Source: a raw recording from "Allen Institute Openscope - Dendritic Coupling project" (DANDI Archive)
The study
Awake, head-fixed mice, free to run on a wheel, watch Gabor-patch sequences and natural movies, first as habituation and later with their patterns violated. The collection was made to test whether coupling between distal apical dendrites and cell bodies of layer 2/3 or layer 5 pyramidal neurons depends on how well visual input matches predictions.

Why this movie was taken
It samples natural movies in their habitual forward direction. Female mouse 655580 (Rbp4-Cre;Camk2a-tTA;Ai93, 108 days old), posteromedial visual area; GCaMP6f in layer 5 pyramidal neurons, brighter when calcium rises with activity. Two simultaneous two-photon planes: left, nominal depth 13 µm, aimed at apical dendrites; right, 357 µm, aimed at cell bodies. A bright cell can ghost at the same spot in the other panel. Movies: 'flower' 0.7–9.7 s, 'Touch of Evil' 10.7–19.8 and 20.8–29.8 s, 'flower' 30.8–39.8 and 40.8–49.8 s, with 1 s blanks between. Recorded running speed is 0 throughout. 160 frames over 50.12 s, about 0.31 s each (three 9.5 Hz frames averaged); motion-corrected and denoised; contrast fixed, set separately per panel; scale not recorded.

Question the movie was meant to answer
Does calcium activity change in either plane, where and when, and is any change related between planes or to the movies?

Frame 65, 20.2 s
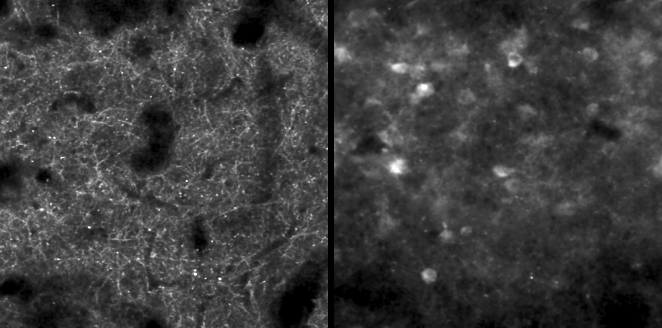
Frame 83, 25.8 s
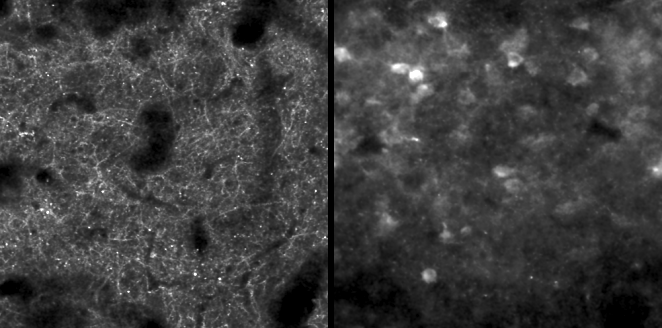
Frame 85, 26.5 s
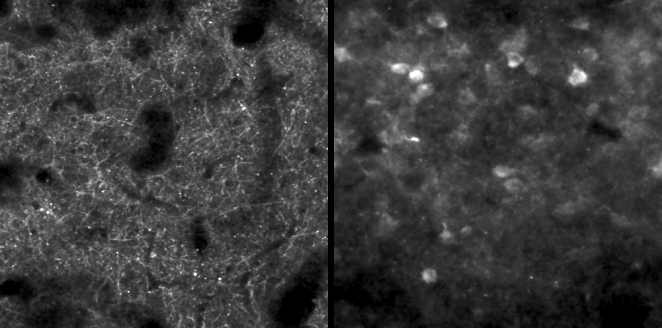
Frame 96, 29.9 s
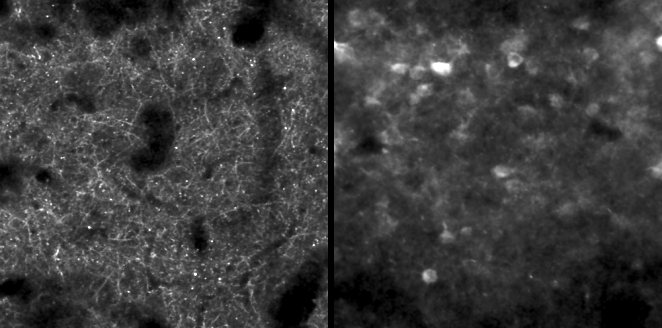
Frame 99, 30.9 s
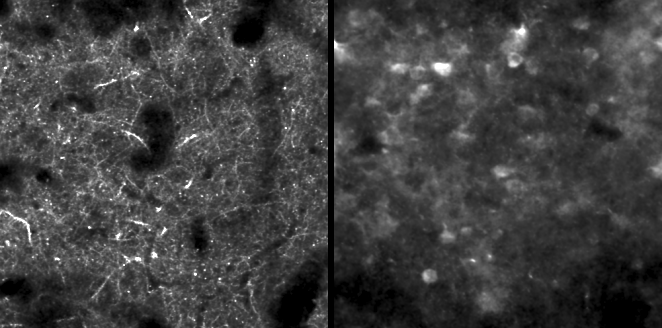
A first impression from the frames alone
One layer 5 soma fires on both sides of both same-movie repeat boundaries and at neither movie switch. Seen in frames and notes: this soma flares at 19.5 and 22.1 s around the 'Touch of Evil' repeat, and at 39.4 and 42.2 s around the 'flower' repeat. It therefore fires shortly before one showing ends and about 1.3-1.4 s into the immediate repeat, for both films. It shows no comparable flare at the matching latency after the two switches to a different movie (12.6 and 32.8 s panels). The late burst comes without the soma below the gap both times, so it is not simply that pair's joint event. Inference: the cell could carry a signal tied to immediate repetition (familiarity, adaptation or sequence context) rather than image content. A slow rhythm of about 20 s in arousal or network state would look the same. There are only two repeats and two switches, and the pattern was picked after looking at many cells.

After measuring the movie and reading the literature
Repeat-boundary cell also fires at a movie switch
A deep-layer visual neuron that seemed to mark the immediate repeat of a film gave the same pair of bursts, at the same times, around a labelled change of film one day earlier, so it is probably not signalling repetition; what does drive it was not tested.

First, what is missing: the finding needs the whole session aligned to every repeat and switch, the film frames and table, raw stacks and pupil. None was available.

The reader saw a layer 5 cell in area PM burst before and after each immediate repeat of a film and not at changes of film. In the main clip that is so: 2 of 2 repeats, 0 of 2 switches. The bursts are large, confined to the soma and free of motion. The reader missed another late burst at 49.5 s.

The rule does not carry over. One day earlier, in a clip of the same mouse with no repeats, a profile within about 3 px of the registered position gives the same pair, at the same phases, around 1 of 4 labelled switches. Among 50 cells, one shows the repeat-only pair and one its mirror image, as shifts would give. Two other mice with labelled repeats yield none in 94 cells. I therefore reject the repetition reading, with one reserve: it depends on the labels being right.

They may not be. In this mouse, with the cell left out, 48 ROIs show 6 of 45 slot pairs alike above r=0.2; five carry different labels and one the same label. The strongest cross-day match beats all 128 off-phase time shifts, but only p=0.052 against shifts within each slot. Contrast between slots peaks when clips are taken to start 2.5-3 s earlier than labelled. The cell's two bursts then sit near 1.6 and 4.3 s in 3 of 3 slots of one kind. My inference, about 60%, is an ordinary movie-responsive cell seen through misregistered labels. Against it, another denoised mouse shows labels agreeing with activity and no such early shift, and a shift alone does not mend the identities.

Rivals remain. Cells may follow the film-and-blank schedule whatever the film: 7 of 22 matched cells keep their phase across days (identity shuffle p<0.0005). A slow rhythm is disfavoured by the 10 s spacing of the last two late bursts and by equal phase on two days, but cannot be excluded without pupil data.

Averaging and denoising could not produce the bursts; the short excerpt, with two repeats and two switches, could readily produce the rule.

Nearest known is PMC8397750: sparse, precisely timed episodes during natural movies, kept over weeks in V1. PMC10619982 reports movie-fields in AM/PM. Nothing here is established as new. The practical lesson, for this mouse only, is to check stimulus alignment before reading film identity or repetition into its activity.

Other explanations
1. Immediate-repetition signal: about 5%. For: 2 of 2 repeats, 0 of 2 switches in the main clip. Against: 1 of 4 labelled switches the day before has the same pair; a burst before the repeat cannot reflect it unless order is predictable; no excess of such cells (1 of 50). Caveat: if labels are wrong, that switch might truly be a repeat, so this test depends on the labels.
2. Firing locked to the film-and-blank schedule whatever the film: about 15%. For: late phases within 0.3 s over three labelled films; this cell's pooled phase locking p=0.007, cross-day p=0.03; 7 of 22 matched cells keep their phase across days at p<0.05, mean r 0.38, identity shuffle p<0.0005. Against: bursts at only 5 of 10 showing ends; ensembles come and go together between slots.
3. Slow network or arousal rhythm near 20 s: about 12%. For: main autocorrelation peak at 20.2 s (0.31), partly alternating ensembles. Against: last two late bursts 10 s apart; other-day value at 20 s only 0.14; same phase on two days, resting and running. No pupil trace, so not excluded.
4. Chance among cells as a full account: about 7%. Enough for the repeat pattern, less so for the cross-day phase.
5. Imaging artefact: about 1%.

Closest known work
Nearest: PMC8397750 (passages opened): V1 layer 2/3 cells respond to a repeated natural movie in sparse episodes, precise in time but variable in gain across weeks. Same: brief episodes at set times, kept across days. Differs: V1 L2/3, one movie, settled labels. Left as new: nothing established; one L5 PM cell over two days would only extend it.
PMC10619982 (passages opened): movie-fields in visual areas including AM/PM and in hippocampus. Differs: 30 s clip, different recordings.
PMC13496207 (first part opened): timing activity in PM/PPC of passive mice is intrinsic, not predictive; bears on the schedule rival; intervals of 0.5-2.5 s.
PMC10849505 (passages opened): V1 gray-period and omission activity after sequence training; sub-second intervals.
PMC10860604 (passages opened): Gabor violations, V1.
PMC8397766 (opening only): drift of natural-movie responses over weeks. PMC10684504 (opening only): multi-day grating familiarity.

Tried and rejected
Repeat-only and switch-only counts under independent and common shifts, three recordings: no excess (rec_15985066 0 pairs where 2.4 expected). Same-label similarity as content test: none (same -0.02, different 0.04, permutation p 0.88). Positive control: in rec_15985066 the labelled repeat has the highest similarity (0.22, next 0.02), so the measure can find a repeat; its best shift runs the other way (0.38 with boundaries 2 s LATER), against a common 3 s offset. In undenoised rec_15984266 flower-flower similarity is at most 0.05, so it is uninformative. One-slot relabelling does not reproduce the kinds (reasoning). Apical partner: 55 and 34 scattered left-panel pixels with r>0.7, not pursued.
Processing: the 3-frame averaging (0.31 s) limits timing but could not make the bursts; denoising could smear neighbouring frames, not create cell-shaped bursts seconds apart; it or the excerpting could shift labels. The 50 s excerpt itself yields the apparent repeat rule, from two repeats and two switches.

